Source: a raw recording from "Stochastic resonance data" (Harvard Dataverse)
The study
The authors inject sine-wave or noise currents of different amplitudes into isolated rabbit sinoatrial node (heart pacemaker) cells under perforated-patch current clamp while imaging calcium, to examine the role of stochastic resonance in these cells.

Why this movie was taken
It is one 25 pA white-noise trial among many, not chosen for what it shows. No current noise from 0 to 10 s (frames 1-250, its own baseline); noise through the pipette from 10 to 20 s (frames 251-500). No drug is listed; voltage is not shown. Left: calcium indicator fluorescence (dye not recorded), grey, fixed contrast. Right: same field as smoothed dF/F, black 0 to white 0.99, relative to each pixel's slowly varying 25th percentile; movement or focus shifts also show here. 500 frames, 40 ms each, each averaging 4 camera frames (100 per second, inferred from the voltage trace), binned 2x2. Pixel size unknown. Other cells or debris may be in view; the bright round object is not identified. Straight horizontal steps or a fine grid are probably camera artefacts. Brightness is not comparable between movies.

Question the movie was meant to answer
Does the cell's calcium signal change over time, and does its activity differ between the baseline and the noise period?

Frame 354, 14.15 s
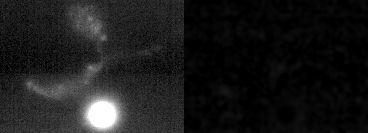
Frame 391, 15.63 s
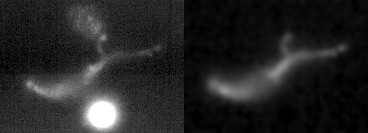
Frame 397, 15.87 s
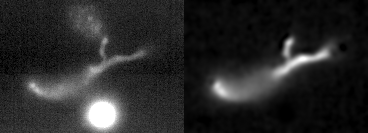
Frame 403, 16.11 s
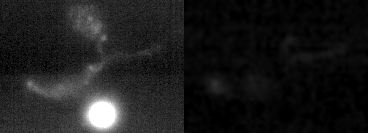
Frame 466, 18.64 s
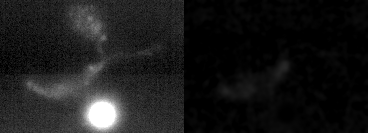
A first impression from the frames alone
Possible concealed fast calcium rhythm (about 0.3 to 0.5 s, later about 0.65 s) under a 4 to 5 s beat. Seen, with event times from the notes: during noise, rises at 12.35, 12.6, 12.95, 13.31, 13.6, 14.07, 14.47 and 14.83 s are about 0.25 to 0.47 s apart; after the next beat, broad rises at 17.43, 18.08, 18.68 and 19.36 s are about 0.60 to 0.68 s apart. Baseline has some spacings near 0.3 s (5.25/5.57, 7.54/7.86, 9.42/9.74 s). Established: healthy rabbit node cells usually cycle at a few hertz. Inference: the cell may still run a clock near its usual rate, with most cycles failing to give a full transient, so full beats would be rare successes of a faster oscillator. That is the situation in which added noise could matter. Caveat: events were picked by eye, mix different sites, and their own duration and refractoriness limit how close they can fall.

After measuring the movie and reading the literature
Weak calcium rises between rare heartbeats, clock unproven
Between its rare full beats this one heart pacemaker cell shows 28 real but weak calcium rises, half of them (14) across the whole cell at once; five late ones are evenly spaced at about 0.6 s, but the rest show no dependable fast rhythm.

What cannot be tested comes first. Neither voltage nor injected current is available, so no mechanism for these rises is shown, and everything below is one cell in one 20 s recording.

This rabbit pacemaker cell beats every 4.1 to 5.2 s and is not quiet in between. Neck and crescent show 22 and 20 weak rises, against 2, 2 and 0 in two cell-free areas and a bright cell cluster. Of the 18 listed times 17 carry a clear neck maximum. Automatic detection finds 28 events: 14 appear in all four cell regions within one 40 ms frame, the other 14 are partial, local or travelling. Scattered light does not explain this: regional correlations stay at 0.72 to 0.91 after background is regressed out. Frame averaging and filtering act over about one frame, too short to make spacings of 0.3 to 0.7 s.

The proposed 0.3 to 0.5 s rhythm is not supported by autocorrelation. In its own window, bumps in that band have p 0.44 and 0.51 or are absent. Pooled neck autocorrelation during noise is negative there. Yet a real rhythm from recording 598, scaled to 5 to 10% and cut the same way, is recovered 8 of 8 times. The test is weak against 25% jitter.

Several measurements point the other way. The nine cell-wide events during noise are spaced 0.32 to 0.46 s, then 0.52 to 0.68 s, more regular than refractory chance (p 0.001 to 0.025). Across 48 detection settings the late window is regular in 43, the earlier noise window in 6, baseline in none. All 28 events pooled are also more regular than chance (p 0.004 to 0.01). Late neck autocorrelation reaches 0.48. Against a clock: the subset was defined after the fact, five late events carry it, the spacing shifts between windows, and the lattice of the four listed late events misses the next beat by 0.27 s. Drive by the injected current is a live alternative.

An effect of noise on the events is neither shown nor excluded: variation is equal, counts are higher in 13 of 15 settings, none significantly, and cell-wide events go from 5 to 9 (p 0.29). Weak rises recur in 3 of 5 other movies; autocorrelation finds no hidden rhythm in those 3.

The source reports noisy subthreshold calcium and voltage in dormant cells. Tsutsui 2021 found no rhythmicity in dormant guinea-pig cells by the same kind of test. The activity is a new case of a known kind; the hidden clock remains undecided and unlikely.

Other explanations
1) A weakly periodic, drifting, cell-wide oscillator near 0.6 s whose cycles mostly fail to become beats (about 20%). For: items a-c and f-g above. Against: 5 late events and 4 intervals carry it; earlier noise window significant in 6 of 48 settings; mean interval shifts from 0.40 to 0.61 s; the 0.64 s lattice of the reader's four late events misses the next beat onset by 0.27 s; baseline not regular.
2) Entrainment or passive response to slow components of the injected current (about 12% as the main cause of the regular late events). For: regularity was found only during noise; the source model aligns releases with low-frequency inward current near 2 Hz. Against: similar events occur without current, and SD is equal. Untestable here.
3) Camera, scatter or movement artefact (under 3%). Cell-free areas follow mid-crescent at slope 0.03-0.06 and the halo at 0.11, against 0.51-0.80 for processes and left end; correlations remain 0.72-0.91 after regressing background out.
4) Selection in the reader's list: supported for the 0.3-0.5 s set (p depends on dead time; 12.95 s is a shoulder, 13.31 s the end of a wave), not enough to explain the late set, which automatic detection also finds with 16.91 s added.

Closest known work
Nearest opened: PMC8063038 (Tsutsui 2021): FFT and autocorrelation of Vm, global Ca and ensemble local release show no rhythmicity in dormant guinea-pig cells and robust rhythm in firing ones; its Fig 4C shows small APs with failed ignition. Same kind of test; differs in species, dormant rather than slow-firing state, no noise current. Left as new: only five evenly spaced cell-wide rises in one slow-firing rabbit cell under noise.
PMC13174630 (source; opened): subthreshold Ca-Vm fluctuations in rabbit cells, amplified by noise; dormant cells before the first AP.
PMC3695077 (Monfredi 2013; opened passages): rabbit local release timing varies and its mean period predicts the next beat; spontaneously beating cells.
PMC9059386 (Guarina 2022 review; opened passages): inferior-node myocytes fire random APs or subthreshold voltage fluctuations; voltage, mouse.
PMC4337365: opened, only general passages on arrhythmia returned. PMC6402562 and PMC6138244: not available, unread.

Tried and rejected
AR2 null kept only as secondary: it absorbs real rhythm (p 0.43 for visibly beating 598 during noise). My first statement that most events are cell-wide was narrowed after counting (14 of 28), and my first verdict of no support was softened after testing that subset. Lattice from late events to next beat: misses by 0.27 s. Column kymograph: baseline step near x=90, used for timing only. Excerpting and averaging: frames average 4 camera frames and depositors may have filtered; pixel noise lag-1 autocorrelation is 0.22 and 0.02 at lag 2, so smoothing is about a frame and cannot make 0.3-0.7 s spacing, though it limits synchrony to 40 ms. Projection: widefield light blurs regions but did not create the correlation. Masking beats leaves 3.3-3.9 s windows, too short for a strong rhythm test. Masks in 576 and 578 also catch neighbouring cells or debris. Voltage and current coherence: impossible here.

